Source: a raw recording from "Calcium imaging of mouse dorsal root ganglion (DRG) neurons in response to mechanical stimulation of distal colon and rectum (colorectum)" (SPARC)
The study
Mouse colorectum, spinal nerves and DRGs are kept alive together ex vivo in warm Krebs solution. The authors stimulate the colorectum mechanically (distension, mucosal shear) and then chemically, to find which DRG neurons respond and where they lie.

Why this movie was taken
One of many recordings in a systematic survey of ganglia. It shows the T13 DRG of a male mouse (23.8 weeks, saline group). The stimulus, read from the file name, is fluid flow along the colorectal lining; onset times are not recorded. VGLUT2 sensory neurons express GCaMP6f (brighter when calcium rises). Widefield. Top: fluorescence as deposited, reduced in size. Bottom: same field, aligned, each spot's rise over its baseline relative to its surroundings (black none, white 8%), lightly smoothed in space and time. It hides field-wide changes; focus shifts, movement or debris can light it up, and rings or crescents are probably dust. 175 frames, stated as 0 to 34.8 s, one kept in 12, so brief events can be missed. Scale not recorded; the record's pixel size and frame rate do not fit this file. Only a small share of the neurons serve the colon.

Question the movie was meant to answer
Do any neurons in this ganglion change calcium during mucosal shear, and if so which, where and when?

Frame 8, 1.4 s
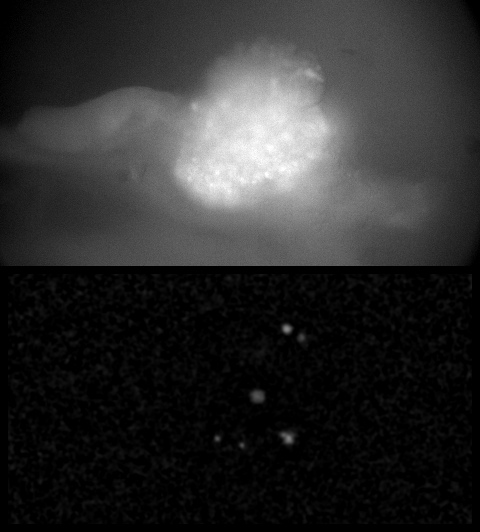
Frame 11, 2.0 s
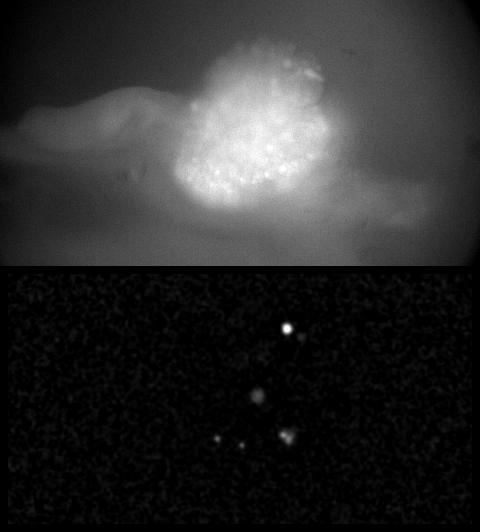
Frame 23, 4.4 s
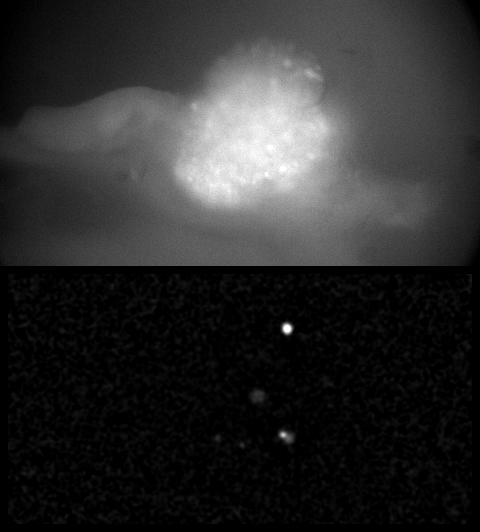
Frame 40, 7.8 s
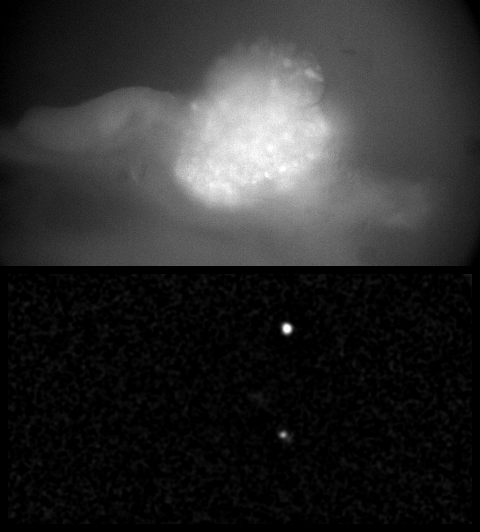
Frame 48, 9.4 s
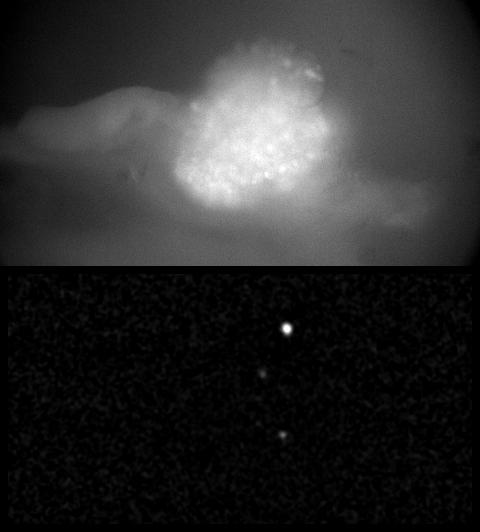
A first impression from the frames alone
One neuron holds a ten-second calcium plateau that ends in a sharp bend. Seen: this soma rises within about a second, stays at the display ceiling for about ten seconds, then shrinks and dims smoothly to near background by about 20 s, without recurring. The earlier notes measured a nearly level plateau and a bend near 11.4 s in the unprocessed fluorescence. No other cell behaves this way. Established: somatic calcium reflects spike entry balanced by pumps and organelles. Inference: a sustained, slowly adapting train that stops suddenly is the simplest reading, and its length may mark the length of a stimulus. A self-sustained plateau in a cell stressed near the torn edge is a rival. It matters because it is the only response whose start and end are both sharp enough to compare with a flow log.

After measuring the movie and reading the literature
One sensory neuron's ten-second calcium plateau
In one of five recordings of a mouse ganglion, one sensory neuron switched on about one second in, stayed bright for about ten seconds and faded over eight more; the event is real, but whether colon flow caused it or set its length could not be tested, and another neuron shows a similar plateau during distension.

What caused this event cannot be tested here: there is no pump log, no flow-free run and no spike recording, and the single fair repeat, the same cell in another shear run, was negative.

The event itself is real. One neuron of 11 active cells detected, near the ragged upper edge of this T13 ganglion, is flat until 0.8 s, climbs for one second to nearly 20% above its surroundings, sags gently to 17% and bends at 11.4-11.6 s into a decay with a 4 s time constant. Position and width stay fixed, so it is neither drift nor debris, and the 'shrinking' is only the display ceiling. Random sites elsewhere reach at most 0.52%. The bend is slightly rounded. Keeping one frame in 12 may hide faster structure, but cannot create it.

The link to flow is weak. The cell was silent in 4 of 4 other recordings of this ganglion, though only two lie near the same focus. Several cells are already lit at the first frame and others start at scattered times. Two of three other shear recordings show field flicker, presumably flow, starting at about 5-6 s. If timing was similar here, the plateau preceded flow; but this movie and the third lack flicker, so flow may instead have been running from the start.

Evidence against my reading: the plateau ends as the whole field dims slightly and the ganglion shifts 0.08 px. A field step that large occurs at 3% of times in this movie, a shift that large at 14%. The change is too small to make the bend optically. It might be flow stopping, starting or a gut movement. I noticed it after looking, and three other long events did not end at unusual disturbances.

The shape is not unique. In a distension recording another neuron rises to 18%, stays up from about 8 to 20 s and bends. The nearest paper, from the same lab, shows spikes fusing into an elevated level by 8 Hz and returning within 1-2 s after sparse spikes; long trains in DRG neurons lengthen decay and can add a plateau (GCaMP6s). So a flat top shows neither a steady rate nor an exact stopping time.

I favour ongoing afferent firing (about 50%) over a flow response (about 35%) and injured-cell discharge (about 10%). The source text read does not describe it; its trace figures could not be seen. What remains new is one more example. Times may be 1.2 times longer if the paper's 50 frames/s is right.

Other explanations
1. Flow response whose end marks flow stopping or changing (about 35%). For: a field-mean step at 11.4 s and a ganglion shift of 0.08 px (SD 0.02) at 11.6-11.8 s, measured away from the cell, coincide with the bend; a field step this large occurs at only 3% of times in this movie. Against: a shift this large occurs at 14% of times; I picked the coincidence after looking; bends or ends of three long events in other movies show nothing unusual (field steps matched at 13%, 37% and 27% of times, shifts 28%, 52%, 32%); similar disturbances occur at 33.8 s here and about 6 s in Lyr2_3; nothing marks the onset; the step could be flow starting.
2. Self-sustained plateau or leak in an injured cell at the torn edge (about 10%). For: edge location, seen once. Against: full return to baseline; a comparable plateau in a different neuron in another movie.
3. Indicator saturation or buffering shaping an ordinary burst so that the bend lags the true end of firing (compatible with any above; about 50% that it matters). For: rounded bend, slow tail. Against: slow sag and a 20% peak show it is not rigidly clipped.
4. Optical artefact (below 2%). Against: stationary soma-sized Gaussian, field change about 1% against 17-20%, no intensity saturation, random sites at most 0.52%.

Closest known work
Nearest: PMC6513768 (opened): same lab and method with intracellular recording; by 8 Hz spikes merge into an elevated level used as a proxy for rate. Same: fused elevation in DRG somata. Differs: electrically driven trains; no ten-second plateau described in the passages read.
PMC7991386 (opened): same preparation, indicator and stimuli; most recordings do not resolve spikes at 4 Hz; no long plateau in the text read.
PMC6709205 (opened passages): GCaMP6s in DRG neurons ex vivo; above 50 action potentials some transients show 'a plateau during the decay phase', and decay lengthens with spike number. Differs: 50 Hz electrical trains, proprioceptor/touch neurons, slower indicator.
PMC11017743 (opened passages): spontaneous DRG activity by in vivo GCaMP6s; warns of saturation. Differs: inflamed paw, in vivo.
PMC5106201 (opened passages): in vivo DRG GCaMP; nothing on plateaus in the passages.
Left as new: only one example of a ten-second non-electrical plateau with a bend in a T13 soma during a shear recording.

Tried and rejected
White wedge along the top row from about 10 s as a motion marker: rejected, nearly the same time course in all five movies of this ganglion. Display clipping making the plateau: rejected, present in unprocessed data. Shrinking soma: rejected. Sigmoid or single exponential: poorer fits. Spike-locked steps: plateau scatter 0.45% against 0.31% late cannot separate spikes from brighter-signal noise at one frame in 12. Bends coinciding with disturbances as a rule: not supported in three other events. Excerpting: one frame in 12 may hide fast fluctuation inside the plateau but cannot create a plateau spanning about 50 kept frames; the lower panel's smoothing, baseline and 8% ceiling are not used for the measurements; widefield blur dilutes the true percentage. Timing: paper gives 50 frames/s and record 60, so durations could be about 1.2 times longer.

